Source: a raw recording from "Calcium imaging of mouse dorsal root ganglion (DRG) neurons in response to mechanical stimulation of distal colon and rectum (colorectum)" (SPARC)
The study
The authors image DRGs ex vivo, still connected to the colorectum, to characterise how colorectal sensory neurons respond to mechanical and chemical stimuli and where they lie across thoracolumbar and lumbosacral ganglia.

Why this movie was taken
It is one of many recordings across ganglia and stimuli. It shows the T12 DRG of a male mouse, 26.4 weeks old, zymosan group (not explained in the record). The file name suggests graded colorectal distension (steps from 15 to 60 mmHg), but this is not certain; onset times are not recorded. VGLUT2 sensory neurons express GCaMP6f (brighter when calcium rises); only a small share of a ganglion's neurons serve the colon. Widefield. Top: fluorescence as deposited, reduced in size. Bottom: same field, aligned, showing each spot's rise over baseline relative to its surroundings (black none, white 4%), lightly smoothed in space and time. This hides field-wide changes; focus shifts, movement or drifting debris can light it up, and rings or crescents during tissue shifts are probably dust on the optics. 175 frames, one in 16 kept, span about 34 s (estimated from other recordings), so brief events can be missed. Scale unknown.

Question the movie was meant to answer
Do any neurons in this ganglion change calcium during the recording, and if so which, when and for how long?

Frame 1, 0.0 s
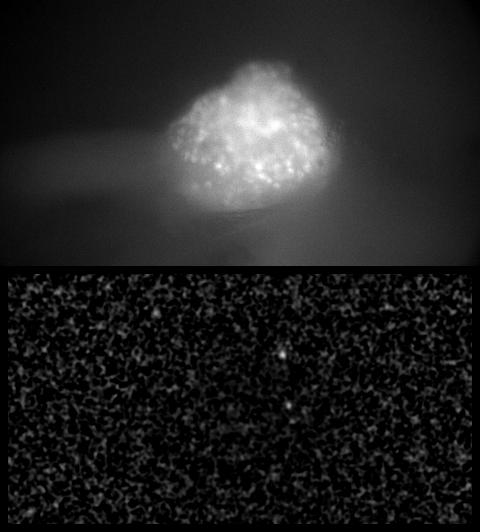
The T12 ganglion holds the cell bodies of sensory neurons whose axons run out to the body wall and viscera and in to the spinal cord. A dim band leaving one side is probably its root or nerve. Each VGLUT2 neuron carries GCaMP6f, so the packed round somata around the ganglion's margin are resolved by their resting fluorescence, while the centre blurs because widefield light collects from cells at many depths. Static brightness mostly reflects indicator level and depth, not firing.

When the colorectum is stretched, mechanosensitive endings in its wall depolarise and send spikes along the axon. Spikes reaching the soma open voltage-gated calcium channels, and GCaMP6f brightens, then fades over a second or so as calcium is cleared. If this is graded distension, low-threshold afferents should respond at early steps and high-threshold ones only later, and only a few cells should respond at all.

Most of the ganglion is quiet now. Two soma-sized spots within it, one toward the apex and one near the middle of the same half, already stand above baseline. They may be neurons with ongoing or recently ended activity, but one frame cannot show this. A fainter spot outside the ganglion cannot be a ganglion neuron and is probably debris or noise.

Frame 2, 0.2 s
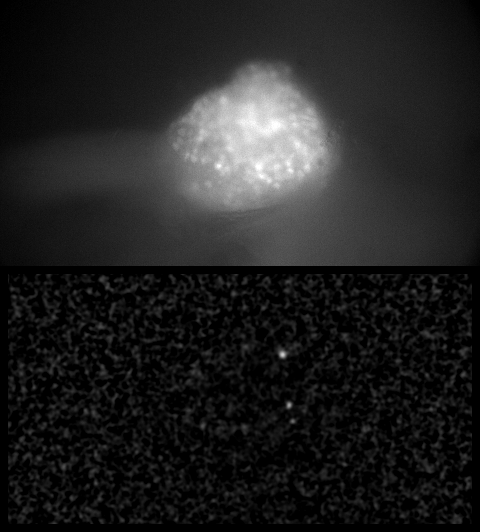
The same two neurons, one toward the apex and one near the middle of that half, still hold calcium above baseline 0.2 s later, so these are unlikely to be single-frame noise. GCaMP6f takes several hundred milliseconds to fade after a burst, so this persistence fits either continued spiking or slow clearance after earlier activity. A small focus shift also remains possible until a spot is seen to rise or fall.

A third, weaker soma-sized spot now stands out just beyond the middle one, away from the apex. It may be another neuron with slightly raised calcium, but a faint trace was there before and the background grain has dropped, so it may only have become easier to see; I would not call it an onset.

The spot outside the ganglion has gone, which favours noise. The other somata show no clear rise, so there is no sign of a broad response.

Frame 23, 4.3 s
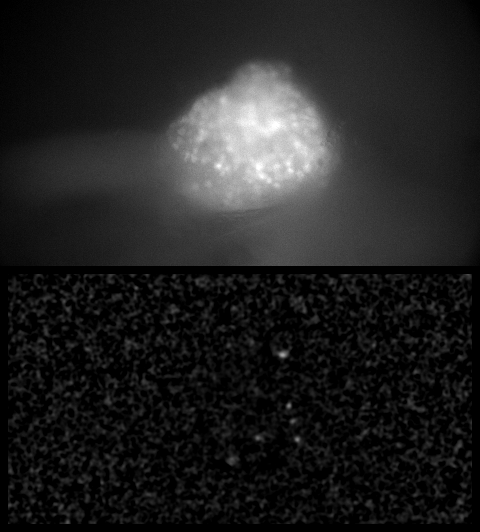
One more neuron probably fired a short train. A soma-sized spot in the cluster of bright somata on the side away from the apex rises between 0.8 and 1.6 s, stays up through 3.5 s and is weaker by 4.3 s. At about 2-3 s, this outlasts a single GCaMP6f transient, so repeated spikes are likely. As its soma is bright at rest, a small tissue shift could imitate part of this. A neighbour in the same cluster is raised only from about 4 s, so it is still a candidate.

The two original spots have persisted for four seconds, too long for clearance after one earlier burst. The middle one, now dimmer, may be a tonically firing neuron. The apical one has flattened beneath a faint arc, but it holds its place. A soma at the very apex also brightens by about 2% near 1.8 s and stays up, too faint to stand out beside the others. Diffuse patches near the base flicker and are not clear events.

Most neurons remain quiet, and no stimulus onset can be inferred.

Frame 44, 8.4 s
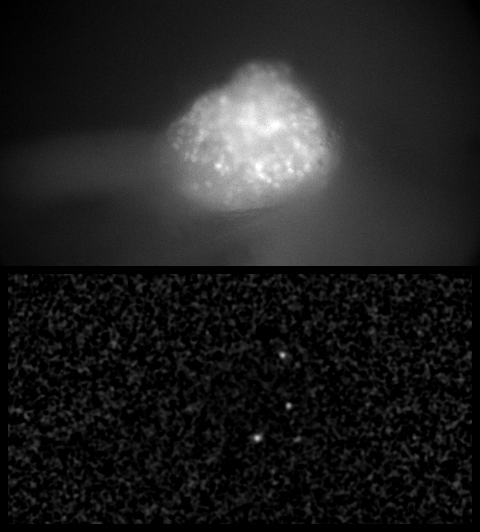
One neuron on the nerve side of the bright cluster away from the apex has probably begun a new bout of firing. Its soma was still raised at 4.3 s, sank into the background by about 6 s, rose by 7.0 s and is now the strongest signal in the ganglion. This rise, fall and return at one spot, without matching changes in its neighbours, favours spike-driven calcium entry over movement. Holding for over a second suggests repeated spikes.

The weak spot just beyond the middle neuron roughly doubles to a peak near 5.9 s, then sinks by about 7.5 s, so it is probably a neuron firing a short train. A soma beside the apical one switches on between 5.7 and 6.1 s and stays modestly up, which makes it a candidate and accounts for part of the apical spot's tail. The middle neuron never drops out and is brighter from 6.4 s, which fits ongoing firing at a varying rate. The apical spot persists, compact and in place. The other cluster cell stays modestly raised and is weaker after 7 s. The patches near the base are gone.

These uncoordinated time courses look more like spontaneous activity than one shared response.

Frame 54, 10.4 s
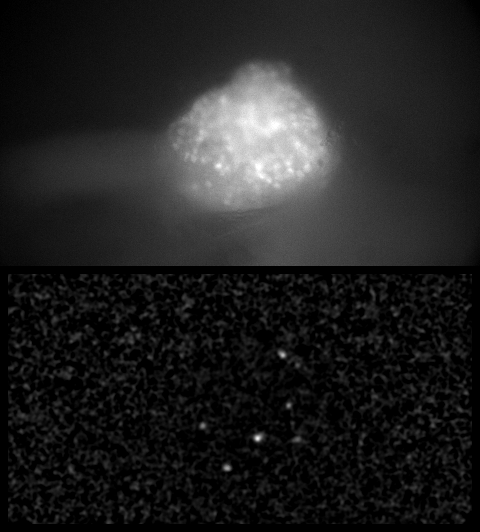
A neuron near the ganglion's base, away from the apex, has probably started firing. After only weak, brief rises earlier, its signal is a trace at 9.2-9.4 s, clear at 9.8 s and strong by 10.2-10.4 s, and it coincides with a small, dim soma. A steady climb over about a second suggests calcium adding up across several spikes. A second soma, on the nerve side, climbs from background between 9.8 and 10.4 s, so it too has probably begun to fire, though this rise alone is short.

The strongest neuron, in the bright cluster, has now stayed up for over three seconds and is brightest at the end, which supports sustained firing rather than one brief burst. The middle neuron continues, slightly weaker. The apical spot persists with its weaker neighbour beside it, and the other cluster cell, faint at 9.8 s, brightens again at 10.4 s.

Staggered additions could mean afferents with different thresholds joining as pressure rises, so my leaning toward spontaneous activity is now less secure. Unrelated spontaneous firing remains possible, and most neurons stay quiet.

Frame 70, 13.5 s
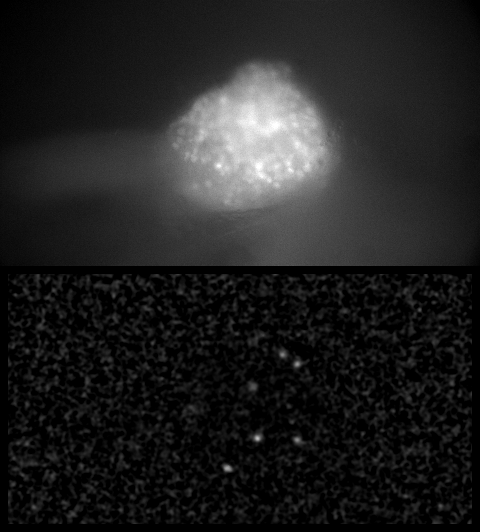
The nerve-side neuron, only just rising at 10.4 s, probably fired a short train. Its soma stays raised through 12.5 s, weakens by 12.9 s and is almost gone at 13.5 s. This outlasts one GCaMP6f transient, so several spikes followed by calcium clearance are likely. The middle neuron also fades from about 11.3 s and is no longer distinct at 13.5 s, so its apparent tonic firing has slowed or stopped.

The base neuron stays active, now for over three seconds, and the strongest cluster neuron continues at a lower level. Its cluster neighbour sharpens into a soma-sized spot at 13.5 s. So does the "tail" beside the apical spot, which is probably a second neuron. A soma at the very apex also gains about 3% over its surroundings between 10.3 and 13.3 s, a slow climb that fits gradually increasing firing. A diffuse central patch could be a deeper cell or a focus shift.

Neurons are dropping out as others join. Rising pressure alone would not predict this, though adapting afferents could do it; unsynchronised spontaneous firing fits at least as well.

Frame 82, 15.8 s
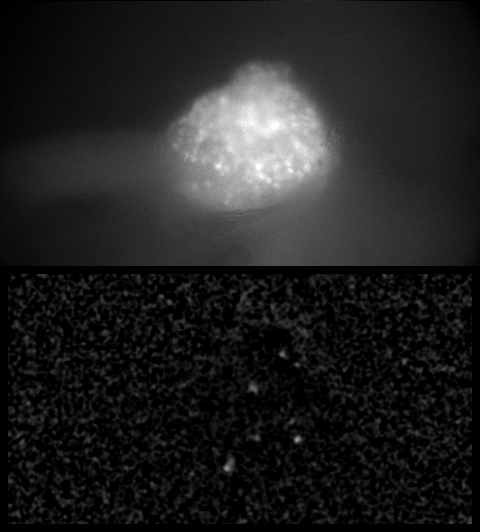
A neuron deep in the ganglion's centre probably fired a train of spikes. The diffuse patch seen at 13.5 s becomes a soma-sized spot by 13.9 s, peaks over about 14.3-15.0 s and then weakens. That rise, hold and decay at one place favours calcium entry over the focus shift I considered earlier; its soft edge fits a cell below the focal plane.

Meanwhile the nerve-side cluster neuron fades stepwise to about half its 13.5 s level. Its bout, begun near 7 s, is winding down, with clearance gaining as firing slows. Its cluster neighbour stays up for the whole interval and is now the stronger of the two. The weak soma beyond the middle neuron, which flared near 6 s, rises again and peaks around 15.2-15.4 s, so it has probably fired a second short train.

The base neuron persists, but a second soma on its apical side lights up from about 14 s, so the signal lengthens. The apex soma holds its new level. A faint arc and dark zone near the apex, with a slight displacement of the ganglion from about 15.6 s, make dimming there unreliable. This turnover still shows no common onset.

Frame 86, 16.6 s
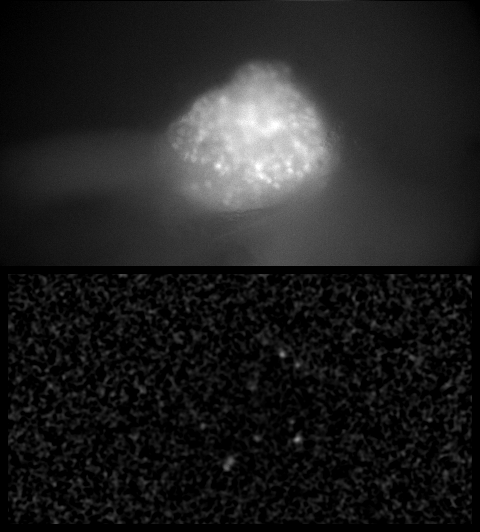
The deep central neuron has probably slowed sharply and is clearing its calcium. Its soft-edged signal holds until about 16.0 s, weakens at 16.2 s and is only a trace by 16.4-16.6 s. With its rise near 13.7 s, that makes a bout of roughly 2.5 s, far longer than one spike's transient.

The brightest cluster cell stays raised, so it is probably still spiking. Its nerve-side neighbour lifts slightly at 16.2-16.4 s and sinks again, a last flicker in its long decline. Near the base, the original neuron weakens while the soma on its apical side strengthens. Opposite changes in two adjacent spots mean two neurons, not one moving cell. On the ganglion's nerve side, the soma that fired from 10 s shows a trace again at 16.6 s.

The dark zone near the apex passes along the flank away from the nerve and is gone by 16.4 s, so it was probably a drifting shadow, although the tissue also moved slightly at this time. Both apical spots outlast it in the same places, which strengthens the case for two active neurons there.

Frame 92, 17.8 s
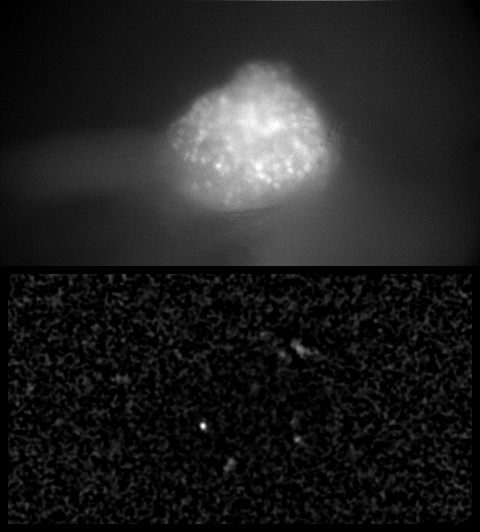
A neuron on the ganglion's nerve side has probably begun a strong train of spikes. Its signal is only a trace at 16.6 s, climbs by 17.0 s, pauses until about 17.4 s, then rises again to become the strongest in the ganglion by 17.8 s. This stepped climb fits a second volley adding calcium before the first is cleared. The signal stays compact over one soma while nearby somata remain quiet, so movement is a poor explanation. It is the same soma that fired from about 10 to 13 s, so this neuron fires in repeated bouts.

The active cluster cell persists at a slightly lower level, and both base somata stay modestly raised. Beside the apex the two spots part company: the second is lost by 17.6 s, while the first dims but stays compact and in place at 17.8 s. A slanted streak then appears beside them along the ganglion's edge. It lies apart from both somata and its shape suggests movement or a drifting shadow, so it does not argue against the first spot being a neuron. One cell starting alone still gives no sign of a shared stimulus onset.

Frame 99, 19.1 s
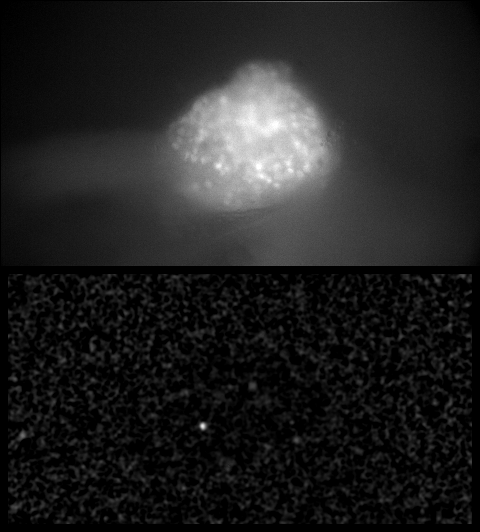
The strong nerve-side neuron is probably still spiking, while most other activity in the ganglion dies down. Its soma holds a high, compact signal from 17.8 s to about 19.0 s and is only slightly weaker at 19.1 s. About two seconds above baseline is too long for one spike's transient, so further spikes are probably replacing calcium as it is cleared.

The base signals sink to a trace by about 19 s and the cluster cell weakens but stays above background, which fits slowing firing with calcium being cleared. The second apical spot went first, and the first fades gradually to a trace by 19.1 s. A slow decline at a fixed place fits a neuron winding down better than a passing shadow.

The deep central neuron returns weakly by 18.4 s and persists, so it is probably firing again at a low rate. A faint spot far out over the nerve is not a soma and is probably debris. At about 18.8 s the whole ganglion is displaced slightly, and no neuron starts firing with it. Neighbouring falls alongside one sustained bout still suggest independent firing.

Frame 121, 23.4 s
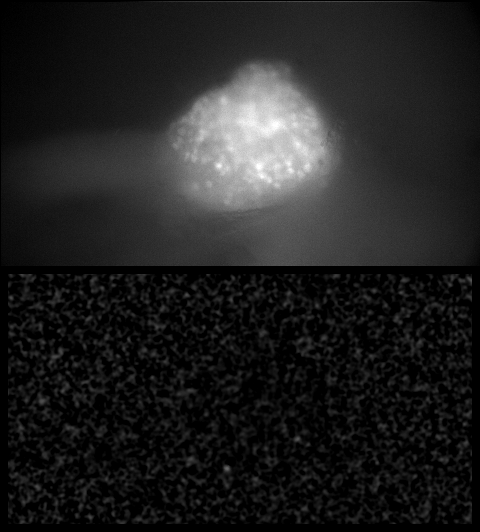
The strong nerve-side neuron has ended its bout and cleared its calcium. Its signal recovers from a dip at 19.1 s to a second peak near 19.7-19.9 s, probably from another volley. It then falls steadily through 20.5 and 21.3 s to a trace at 22.1 s and is gone by 22.7 s. With its start near 16.7 s, that makes between five and six seconds above baseline. The roughly two-second decline probably combines tapering spikes with calcium extrusion and buffering.

The base neuron, at the same small, dim soma as before, climbs again from about 21.5 s, is distinct by 22.7 s and persists at 23.4 s, probably firing at a low rate. The cluster cell sinks to background by about 21 s but reappears weakly from 23.1 s, and the soft central spot is lost. The apex soma stays raised.

The streak along the apical edge returns only around 19.9-20.1 s, again favouring movement or a shadow. The ganglion stays slightly displaced throughout, as if pulled and held, yet it is now at its quietest, with no shared response.

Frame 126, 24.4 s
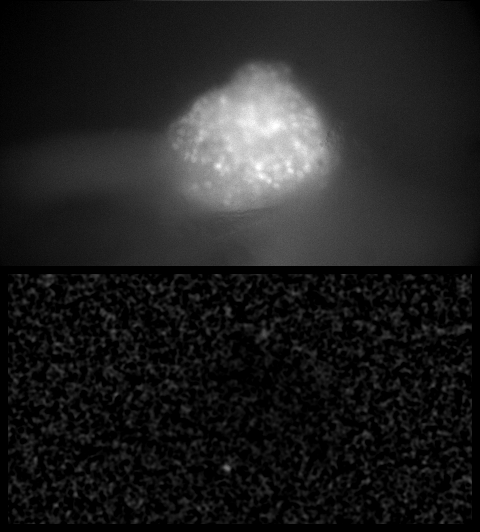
The base neuron is probably still firing at a low rate while almost every other cell rests. Its compact signal stays over the same small, dim soma for the whole second and strengthens slightly by 24.2 s. Since it was already distinct at 22.7 s, it has now lasted at least 1.7 s. One spike's GCaMP6f transient would have faded noticeably by now, so occasional further spikes are probably topping up calcium about as fast as it is cleared.

The cluster cell, briefly back since 23.1 s, fades from about 23.8 s. That is also when the ganglion settles back from its slight displacement, so part of this fade could be movement. The faint spot near the apex at 24.4 s is the apex soma that climbed before 13.3 s and has stayed raised since. Held for over ten seconds through the displacement, it is probably a neuron firing steadily. A brief patch far out along the nerve holds no soma and is probably debris or noise. No group of neurons responds together.

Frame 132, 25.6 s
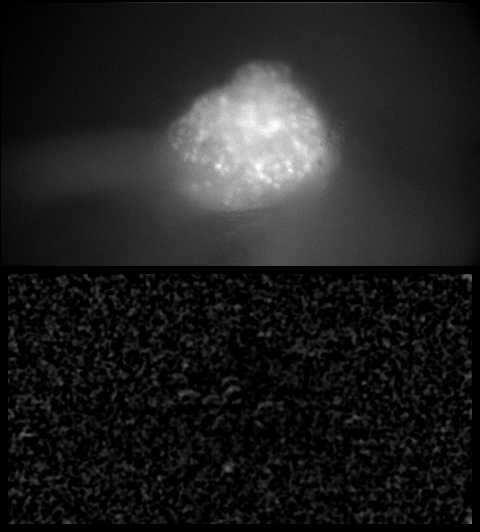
The base neuron's calcium is probably declining as its firing slows. Its compact signal holds until about 25.0 s, briefly broadening toward the apex from 24.8 s, drops by 25.2 s, then partly recovers at 25.6 s. With its return distinct by 22.7 s, that makes about three seconds above baseline, which fits low-rate spiking that clearance is starting to outpace. The dip coincides with the start of tissue movement, so part of it could be a focus change.

The ganglion itself is displaced abruptly, within a fraction of a second. From about 25.4 s, thin arcs appear together across the nerve-side half, with a short streak far out over the nerve where no somata lie; crescents like these fit dust on the optics, not calcium. Distending the gut could tug the ganglion this way. A gut contraction is less likely if the bath held nifedipine, as in the published version of this preparation (PMC6513768). The apical-edge streak returns at 24.6-24.8 s, again without a convincing soma shape. No new neuron starts firing as the tissue moves.

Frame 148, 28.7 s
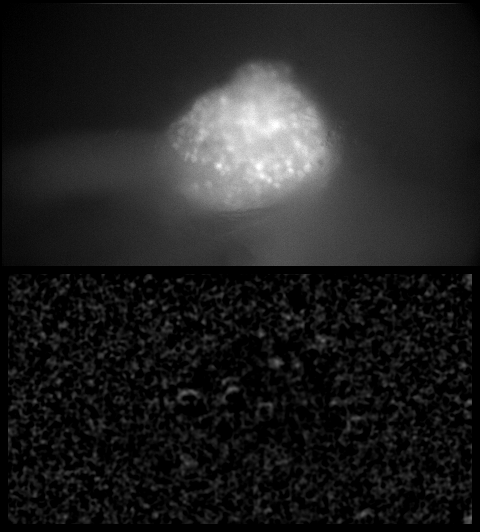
The ganglion has been displaced and is held displaced, while at most one neuron starts firing. The thin arcs in the nerve-side half hold their places for the whole three seconds, while the somata stay as sharp as before. That fits a lasting sideways shift with little change of focus, with dust on the optics making the arcs. A similar arc well outside the ganglion at 27.7-28.1 s supports this. A sustained pull from a distended gut would do this; slow drift would not start so abruptly and then hold steady.

The base neuron's signal is lost by 26.2 s, so its bout has probably ended. In the apical half, a soft-edged spot beside the former apical neuron is up from about 26.8 s and stays in place through 28.7 s. That is too long for a single spike's transient, so repeated spikes are plausible, but it appears only while the tissue is displaced and remains a candidate. Fainter patches beside it and near the base at 28.7 s are too brief to judge. The apex soma stays raised, as before. Even with the tissue displaced, no group of neurons responds together.

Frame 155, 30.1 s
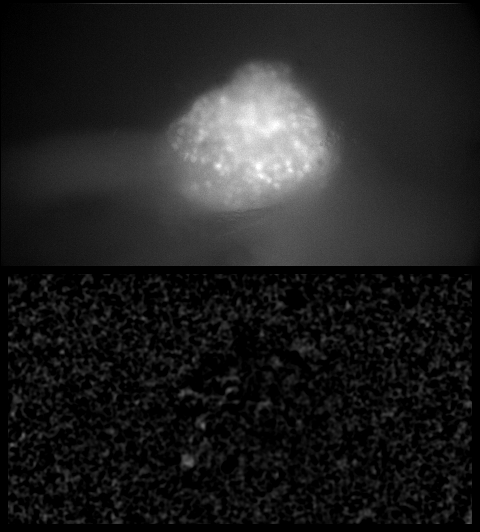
A neuron near the ganglion's base, on the nerve side, has probably begun a bout of spiking. The patch I called too brief to judge at 28.7 s stays over one small, dim soma, strengthens by 29.7 s and is still high at 30.1 s. A climb over about a second suggests several spikes adding calcium faster than it is cleared. It lies several soma widths from the base neuron that fell silent near 26 s, so this is a different cell, not shown active before.

Movement explains this rise poorly: the displacement holds steady until about 30 s while this soma brightens, then begins to release. The apical-half candidate weakens as its neighbouring patch disappears, so firing there remains unproven. A small spot between the new base cell and the arcs climbs from about 29.7 s and is clear at 30.1 s. It sits exactly on the nerve-side soma that fired near 10 and 17 s, so that neuron is probably starting another bout, though the tissue is moving. Two cells beginning a second apart, late in the displacement, favour independent activity over a shared response.

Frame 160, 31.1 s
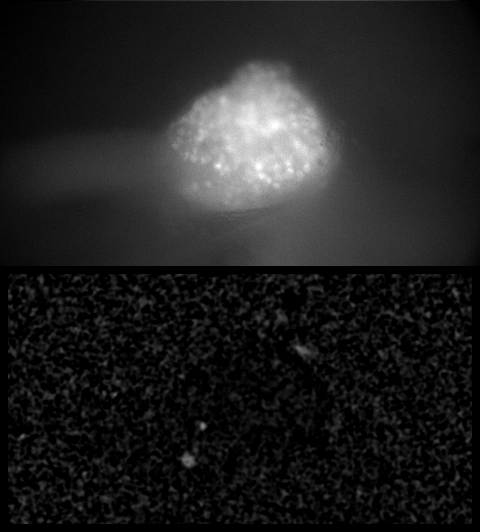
The nerve-side base cell is probably still spiking, now more than two seconds into this bout. Its signal dips slightly at 30.3 s, peaks at 30.7-30.9 s and is only a little lower at 31.1 s, over the same small, dim soma. That is too long for one spike's transient, so further spikes are probably replacing calcium as it is cleared.

The nerve-side neuron that fired twice before stays compact and in place for the whole second, strengthening until 30.7 s, so a third bout is now likely. It keeps this level after the tissue has moved back, which a focus change would not explain.

The ganglion has settled back: the arcs are gone by 30.5 s while both spots remain. The displacement was therefore reversible and lasted about five seconds, with an abrupt start and end. A pressure step applied to the gut and then released would have this form, though no pressure is recorded here. The apical-edge streak returns at 30.9 s beside a dark band, again fitting movement or a shadow. Two cells active together do not make a shared response.

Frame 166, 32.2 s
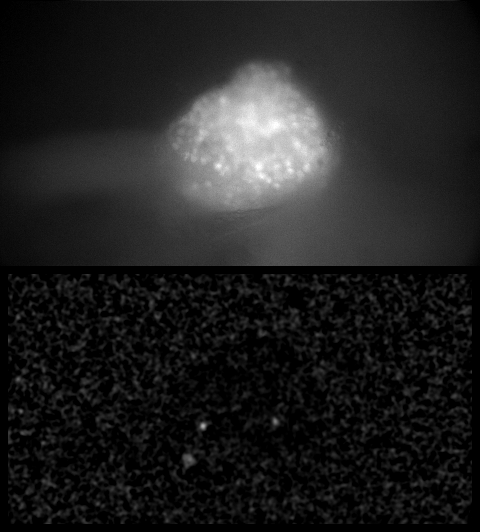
A third neuron, just apical to the bright cluster, has probably begun to fire. It shows nothing clear above background at 31.3 s, a trace at 31.5 s, then a climb to a compact spot by 31.9-32.0 s that is still up at 32.2 s. A rise over about half a second suggests several spikes adding calcium. It starts more than a second after the ganglion settled back, so movement is a poor explanation.

The nerve-side neuron strengthens to become the brightest signal, well after the arcs vanished, which supports continued spiking in its third bout. Meanwhile the nerve-side base cell has weakened from its peak near 30.8 s, so its firing has probably slowed and clearance is gaining. One cell falling while two rise is hard to explain by a single tissue movement.

The apical-edge streak and its dark band fade by about 31.7 s, again fitting a passing shadow or movement. These staggered changes still show no common onset.

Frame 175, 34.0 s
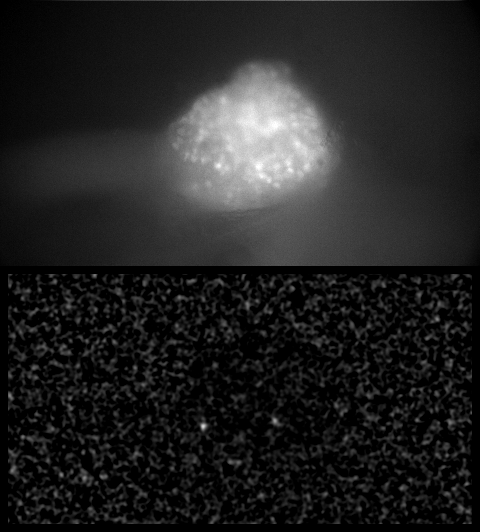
The nerve-side base cell has probably stopped firing and is clearing its calcium, while two other neurons keep spiking. Its signal holds until about 32.4 s, weakens and spreads by 32.8 s, falls to a trace by about 33.6 s and is lost in the grain at 34.0 s, so this bout lasted roughly five seconds. The slow fall suggests spiking tapered off as calcium was extruded and buffered.

The nerve-side neuron stays compact and nearly steady, now for about four seconds, which fits further spikes replacing cleared calcium. The neuron just apical to the bright cluster dims slightly around 32.8 s and strengthens again from 33.4 s, probably from another few spikes. The apex soma is also still raised. The grain is coarser at 34.0 s, so I would not read small changes there.

As the recording closes, the ganglion has shown about ten neurons active in separate bouts, mostly of seconds. None began firing with either of the two sudden displacements of the ganglion, which favours independent, possibly spontaneous firing. Without pressure timing, responses with different thresholds and adaptation cannot be excluded.

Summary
DRG neurons carry signals from endings in body wall and viscera toward the spinal cord. Spikes reaching the soma let calcium in through voltage-gated channels, so GCaMP6f brightens, then fades as calcium is cleared.

Here most neurons stayed quiet while about ten fired separate bouts, mostly lasting seconds. One nerve-side neuron fired three times (about 10-13, 16.7-22 and 29.8 s to the end). The strongest cluster neuron was up at 1-4.7 s and from 6.6 s, fading from 13.5 s to baseline near 19 s; its neighbour was up from about 4 to 20 s and briefly near 23.5 s. A middle neuron was active from the start to about 13 s, an apical one from the start to about 18.5 s, and a deep central cell mainly from 13 to 17 s. A base neuron fired at 9.4-19 and 21.7-26 s; a different base cell, several soma widths nearer the nerve, fired at 28.7-33.5 s. A soma at the apex climbed from 10.3 to 13.3 s and stayed up. The ganglion was displaced twice, slightly at 18.8-23.8 s and about three times as far at 25.3-30.3 s, recovering each time.

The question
Yes, some neurons change calcium. The nerve-side neuron is clearest; the strongest cluster neuron, the base neuron, the deep cell and the neuron just apical to the cluster (from 31.5 s to the end) are also convincing. The apical spot held one place for 18 s and is probably a neuron, distinct from the streak beside it. Its companion spot and the apical-half spot of 26.8-30 s remain doubtful. Durations are approximate. Pressure was not recorded and there is no colon tracer, so colonic identity cannot be assigned. The displacements suggest when pressure was applied, and no neuron began firing at either onset, so this focal plane shows no clear distension response.

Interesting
First, the displacements probably mark distension. Each lasted about five seconds with abrupt edges, matching the published protocol of 15, 30, 45 and 60 mmHg steps of 5 s (PMC6513768). Nearly the same two appear in another T12 recording and one from T13, both probably distension, but not in a T12 shear recording. One L1 recording also labelled distension lacks them, so the link is inferred. They may be the 45 and 60 mmHg steps, with smaller steps unseen. That preparation bathes the tissue in nifedipine, which makes gut contraction a less likely cause. A synchronised pressure trace would settle this.

Second, firing did not follow those steps. In the published classes, low-threshold afferents respond at all four pressures and high-threshold ones at the upper three; here the nerve-side neuron rose about two seconds before one displacement, fell during the next and rose again near its end. I lean toward ongoing firing, perhaps raised by zymosan. Zymosan and control mice recorded without distension would test this.

Third, somata at the positions of the nerve-side and base neurons also fire in the same ganglion's shear recording, so their activity is not tied to distension. They could be spontaneously active or respond to both stimuli, as muscular-mucosal afferents do. Lidocaine on the peripheral nerve would separate soma-generated from peripheral firing; in another inflammatory model it silenced spontaneous DRG activity (PMC11017743). Tetrodotoxin would be less decisive, because many nociceptors carry resistant sodium channels.

